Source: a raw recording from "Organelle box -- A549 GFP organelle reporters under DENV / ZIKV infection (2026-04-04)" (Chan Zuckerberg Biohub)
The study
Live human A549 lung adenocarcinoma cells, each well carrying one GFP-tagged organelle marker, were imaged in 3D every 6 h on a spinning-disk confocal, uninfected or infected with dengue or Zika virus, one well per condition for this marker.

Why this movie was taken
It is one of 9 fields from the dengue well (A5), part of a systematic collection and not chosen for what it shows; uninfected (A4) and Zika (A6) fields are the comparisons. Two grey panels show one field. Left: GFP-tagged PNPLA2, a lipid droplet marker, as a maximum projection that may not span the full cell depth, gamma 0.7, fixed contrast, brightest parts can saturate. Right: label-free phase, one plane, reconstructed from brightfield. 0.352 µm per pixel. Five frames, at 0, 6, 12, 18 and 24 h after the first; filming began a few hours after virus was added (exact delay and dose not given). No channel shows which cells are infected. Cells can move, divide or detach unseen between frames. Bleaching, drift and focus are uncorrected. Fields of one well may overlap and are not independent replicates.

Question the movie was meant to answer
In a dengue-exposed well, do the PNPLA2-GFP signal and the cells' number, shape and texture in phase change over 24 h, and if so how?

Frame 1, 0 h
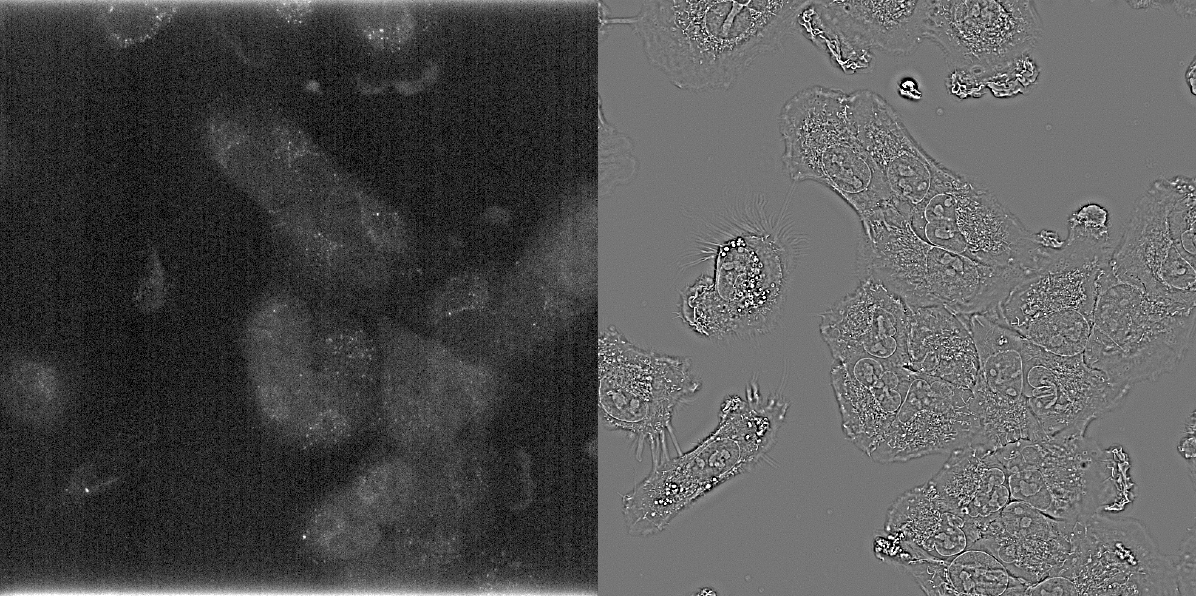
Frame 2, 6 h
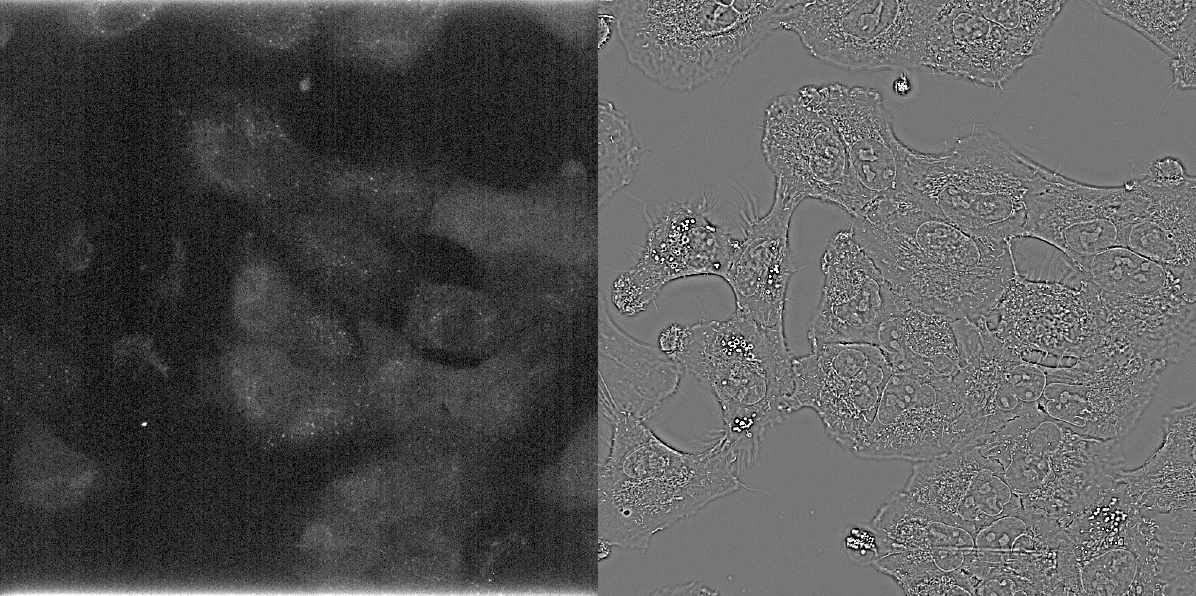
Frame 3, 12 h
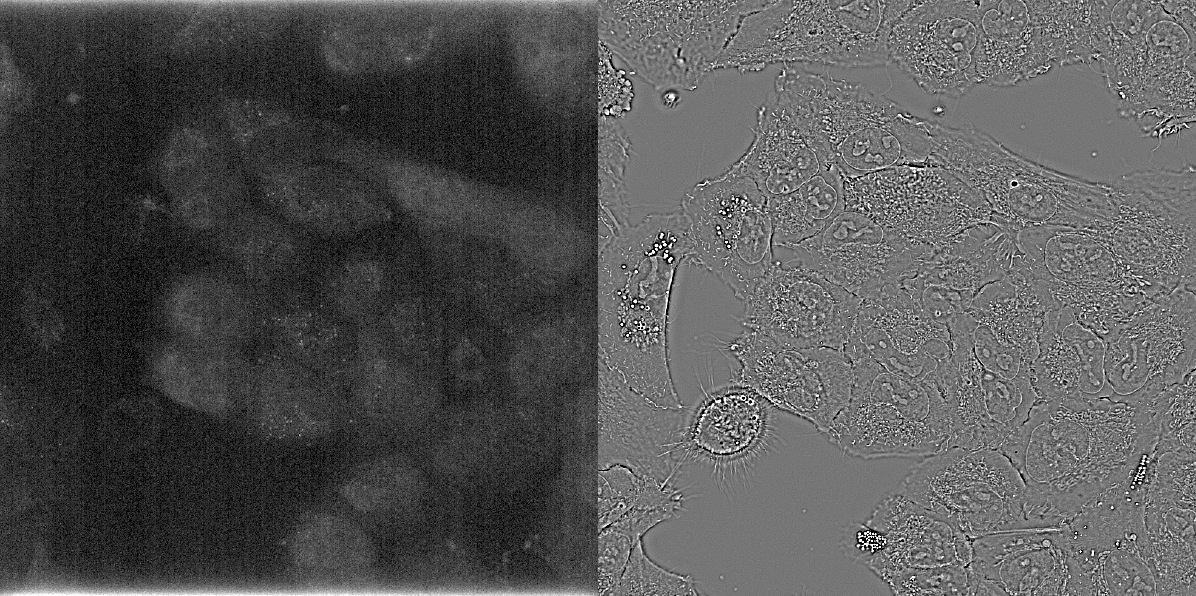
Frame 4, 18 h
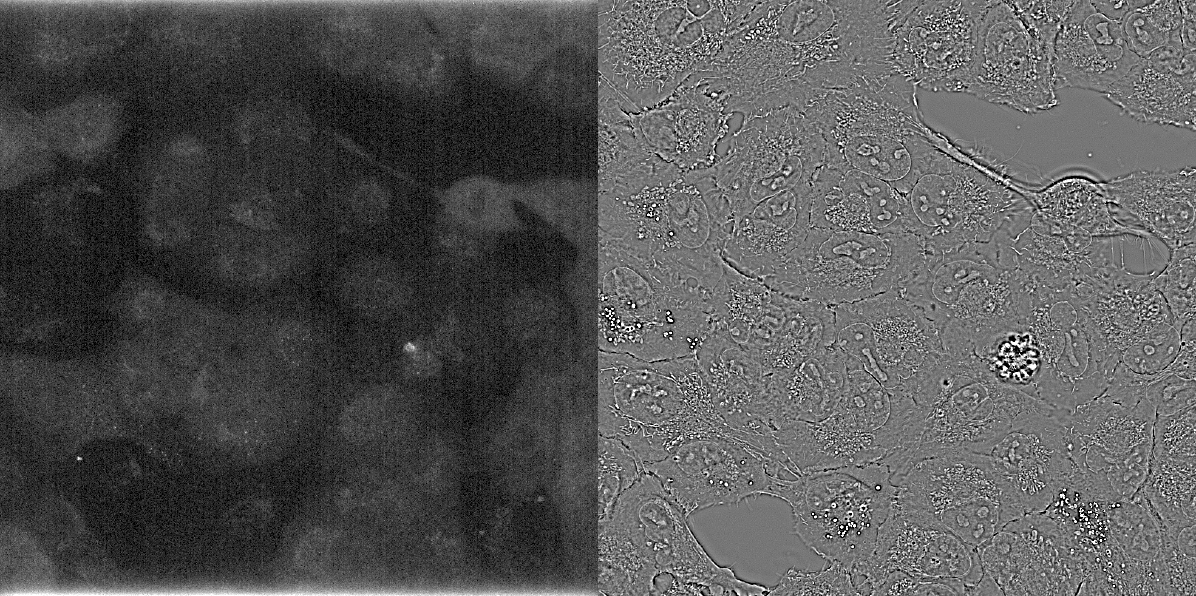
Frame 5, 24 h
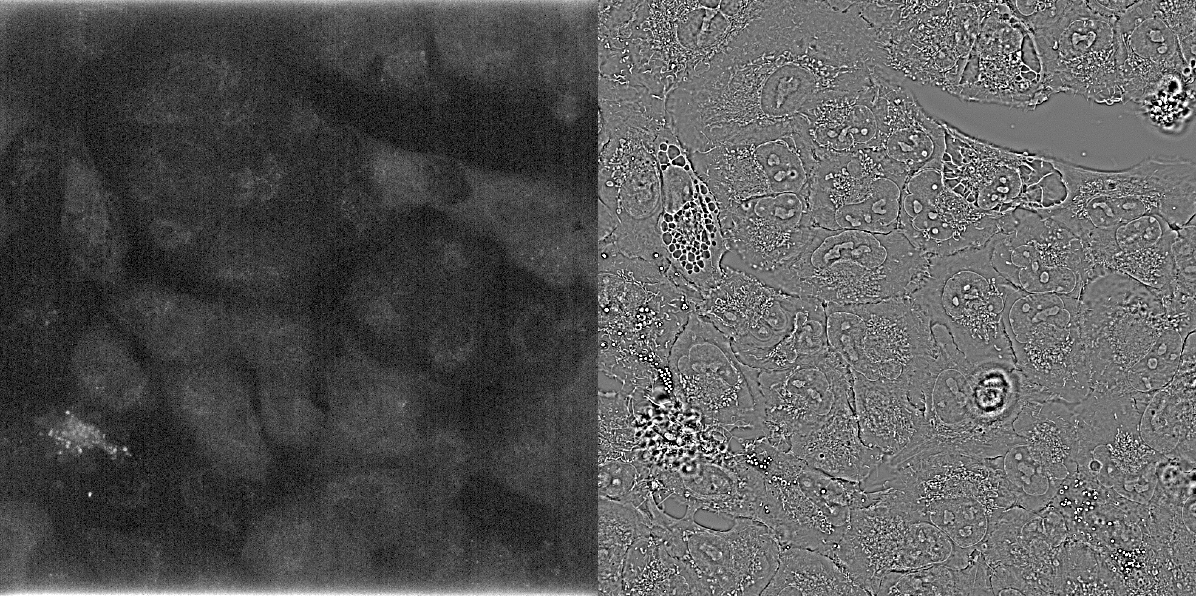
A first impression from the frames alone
One attached cell is packed with clear, dark-walled vacuoles at 24 h. Seen: many closely packed clear compartments fill an elongated cell that still sits in the sheet. No cell at 0-18 h looks like this. PNPLA2 haze remains between the spaces and no bright lipase rims are visible. Per the notes, similar cells occur in other virus-exposed fields and not in the sampled uninfected ones. Inference: swollen ER, macropinosomes or endolysosomes are more likely than lipase-coated droplets. The state arose within one 6 h interval. Infection is possible but not shown.

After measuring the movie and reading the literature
One cell fills with foam-like vacuoles after virus exposure
At 24 h one lung cancer cell in a dengue-exposed well was packed with dozens of bubble-like compartments; milder, less certain versions appeared in two other virus-exposed fields and none was seen in three uninfected fields.

What could not be tested comes first: these movies carry no label for infection, ER, lysosomes, fluid uptake or neutral lipid, and there is one well per condition. Cause and membrane source are therefore open.

What is seen is clear. At 24 h one attached, elongated cell is filled with closed compartments around a still-outlined nucleus. I segmented about 78, median diameter 1.7 µm, filling about 39% of the foam region. Interiors are dark and walls bright, the reverse of the first description. No such cell is visible at 0-18 h.

This full foam form is 1 cell in 1 of 3 virus-exposed fields and 0 of 3 uninfected fields, which alone shows no association. Milder cells with mostly peripheral compartments number about five: two more here, two in DENV_5 and one in ZIKV_1, scored by unblinded eye. None was seen in the three uninfected fields. Some of the five could be gaps around retracting cells.

A compartment detector gives 59, 26 and 38 in virus-exposed fields at 24 h against 9, 8 and 11, in the same order at six threshold pairs. Against this, it also counts out-of-focus rounded bodies, the gap narrows at lax thresholds, and its cluster score finds nothing in DENV_5 or ZIKV_1.

Could the imaging have produced it? The foam cell's closed walls are sharp in a plane where neighbours look ordinary, so an artefact is unlikely. But phase is one plane, so earlier vacuoles above or below it could be missed; six-hour sampling cannot time the onset; and the blurred GFP maximum projection could hide thin lipase rims. The likely forerunner at 18 h, a GFP-bright cell with a ruffled edge, was not tracked.

PNPLA2-GFP is lower over compartments than walls in the one cell measured, and the dark interiors contrast with bright nucleoli. Lipid droplets are thus unlikely. Swollen ER leads because it is reviewed for Zika-infected cells, the nearest paper I opened; macropinosomes, which A549 cells can swell under a drug, and non-viral stress remain open. Dengue exposure is reported to vacuolate blood monocytes. What may be new is only the look in a dengue-exposed A549 well; the central Zika paper could not be opened.

The decisive test is ER-lumen and dextran imaging every 10-15 min from 18 to 24 h, then viral antigen staining and blind scoring in replicate wells. The archive's NCLN and LAMP1 wells offer a first check.

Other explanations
1. Sporadic stress, ordinary dying cells or a well effect unrelated to virus: about 0.3. For: one well per condition, very few cells; rounded bodies also occur in uninfected wells. Against: no attached vacuolated cell in 3 of 3 uninfected fields.

2. Macropinosome or endolysosome swelling, virus-linked or not: about 0.2. For: packed phase-lucent vacuoles; A549 cells undergo methuosis under jaspine B (abstract); likely forerunner has a ruffled edge. Not testable without dextran or LAMP1.

3. Lipid droplets: about 0.03. Against: GFP lower over compartments (one cell); polygonal packing; many compact droplets in the frame are bright-centred. Caveats: lipase need not coat every droplet, and droplet contrast can flip with focus.

4. Reconstruction or focus artefact: about 0.02 for the foam cell, since neighbours in the same plane are sharp and ordinary. For the five milder cells, retraction gaps or cell-in-cell remain credible (about 0.25); GFP is dark in some of the large spaces.

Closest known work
Nearest opened: PMC6971992 (passages), review of extensive ER-derived vacuoles and paraptosis-like death in Zika-infected cells, citing Monel 2017. Same general look; differs in virus and in having ER evidence. Left as possibly new: the look in one dengue-exposed A549 well, without proof of infection.

PMC8121593 (passages): dengue-exposed whole blood, 82.5% vacuolated mononuclear cells against 24.1% mock at 24 h, linked to TNF-alpha. Same virus; differs in cell type and proposed cause.

PMC7508361 (passages): Zika-infected human myoblasts, strong vacuolation by EM at 48 h; differs in virus, cell, method.

PMC9555206 (passages): Zika-induced vacuoles in neural progenitors; differs in virus and cell.

PMC11721386 (passages): virions gather in dilated ER cisternae; whole-cell foam not in the passages found.

PMC3966871 (passages): dengue-2 A549 proteomics, ER chaperone HSPA5 listed among altered proteins; no morphology in the passages found.

PMC9640912 (keyword search only): live ER imaging in dengue infection; no match for vacuol, dilat, swollen or A549.

PMC9431523 (passages): Zika cytopathic effect in A549 by impedance; no vacuole passage found.

PMC9267113 (not opened, abstract): A549 methuosis under a drug.

PMC5470047, Monel 2017: attempted, not in the open collection.

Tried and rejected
First detector missed the visible cell and was discarded. Cluster scoring found the foam cell and a clumped body but no milder cell, so it gives neither a rate nor support for repetition. Detector counts were not re-run with rounded bodies masked out, so the field difference partly reflects rounded bodies. Frame 4-5 drift estimate (-25, +24 px) judged unreliable because frame correlation is near zero. A GFP-bright ruffled cell at y130 x100 in frame 4 (170) is nearer the foam cell (135-166) than the adjacent droplet-bearing cell (75), but was not tracked. Candidate forerunners of the two milder cells sit at similar places in frame 4 without compartments. Folder other8 was listed in /data but was not one I had opened, and all five opens were used, so it was left unread.

